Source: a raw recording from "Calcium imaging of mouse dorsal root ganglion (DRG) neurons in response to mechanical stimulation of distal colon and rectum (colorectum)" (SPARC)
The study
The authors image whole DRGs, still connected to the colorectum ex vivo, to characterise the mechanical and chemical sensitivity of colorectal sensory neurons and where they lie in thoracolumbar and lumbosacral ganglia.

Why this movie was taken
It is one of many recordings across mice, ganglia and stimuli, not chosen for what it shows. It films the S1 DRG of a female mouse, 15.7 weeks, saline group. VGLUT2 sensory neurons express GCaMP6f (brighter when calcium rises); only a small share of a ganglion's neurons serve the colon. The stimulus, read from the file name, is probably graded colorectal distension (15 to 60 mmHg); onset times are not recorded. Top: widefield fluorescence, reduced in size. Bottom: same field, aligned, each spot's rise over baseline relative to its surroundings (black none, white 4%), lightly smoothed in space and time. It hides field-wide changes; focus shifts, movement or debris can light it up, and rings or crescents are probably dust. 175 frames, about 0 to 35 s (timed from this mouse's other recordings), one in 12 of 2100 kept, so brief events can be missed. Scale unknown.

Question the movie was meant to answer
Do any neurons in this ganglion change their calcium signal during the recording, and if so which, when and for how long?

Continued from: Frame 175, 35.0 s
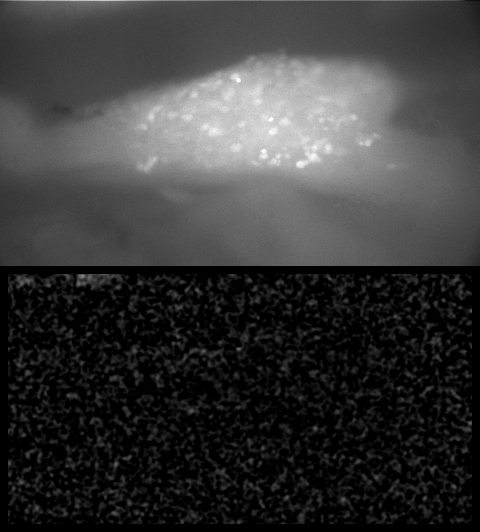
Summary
Each VGLUT2 neuron in the S1 ganglion sends one axon branch to a peripheral tissue and one to the spinal cord. Spikes that invade its soma open calcium channels and brighten GCaMP6f, and pumps and buffers then restore resting calcium. In this movie the ganglion was quiet until about 9 s, apart from a doubtful flicker in one soma near 7.8 s. That neuron, on the side toward the longer taper, then fired in four periods: about 8.9 to 11.5 s, 12.3 to 18.5 s, 19.1 to 24.9 s, and two brief bursts at 25.5 to 26.4 s and 28.8 to 29.4 s. It was strongest in a plateau at 22.3 to 23.9 s, about 3.6% in the map and 6% over its surroundings in the unsmoothed fluorescence. It was then silent to 35.0 s, and no other neuron responded convincingly. The preparation was also pulled aside four times, for about 4 to 5 s each, and relaxed in between; the firing largely kept step. This would suit a colonic afferent driven by stepped distension, but no pressure was recorded.

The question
Yes: one neuron changed its calcium signal, intermittently from about 8.9 to 29.4 s. It is moderate at 12.7 s, near the top of the scale at 22.3 s, weaker but real at 25.7 and 29.0 s, and absent at 0, 28.0 and 35.0 s. The crescents at 25.7 s come with tissue displacement and are not counted. The movie answers which neuron, when and for how long clearly for this cell. It answers only partly for the ganglion, because deep, brief or very weak responses could be missed and the background correction hides changes shared by many cells. It does not show what caused the firing, since stimulus onset is unrecorded.

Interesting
1. The pulls, at about 6.8 to 10.8, 12.5 to 17.2, 19 to 24 and 25.5 to 30.3 s, grow from one to the next. Earlier work on this preparation used 5 s distension steps of 15, 30, 45 and 60 mmHg (PMC6513768), so they may be those steps. Another probable distension recording of this ganglion (lyr2_2) shows a similar series with the same soma firing in it, whereas a shear recording (lyr1_3) shows no such pulls. If so, the cell has a low threshold. I am fairly confident of the coupling, less of the pressures. Pressure recorded with the frames would test this.

2. The neuron fired hardest in the third pull and only briefly in the fourth and largest, though that displacement was held and a later small burst shows that the soma could still be seen. The ending may adapt, be slackened by bowel contraction, or have spikes failing to enter the soma. Confidence in the cause is low. Simultaneous soma and axon recording, with contraction blocked, would separate these.

3. The same soma also fired, intermittently and more weakly, in the shear recording. Responding to both stimuli would make it a muscular-mucosal afferent in the earlier classification (PMC6513768). Firing in three recordings makes an isolated spontaneous episode less likely, but ongoing spontaneous activity could still contribute. Repeated stimuli with unstimulated controls and colonic retrograde tracing would test this.

4. The responder lay in a dim gap between brighter somata, so bright cells may hold more indicator or be less healthy rather than more active. This is one cell, so confidence is low; comparing resting brightness with responses across many recordings would test it.

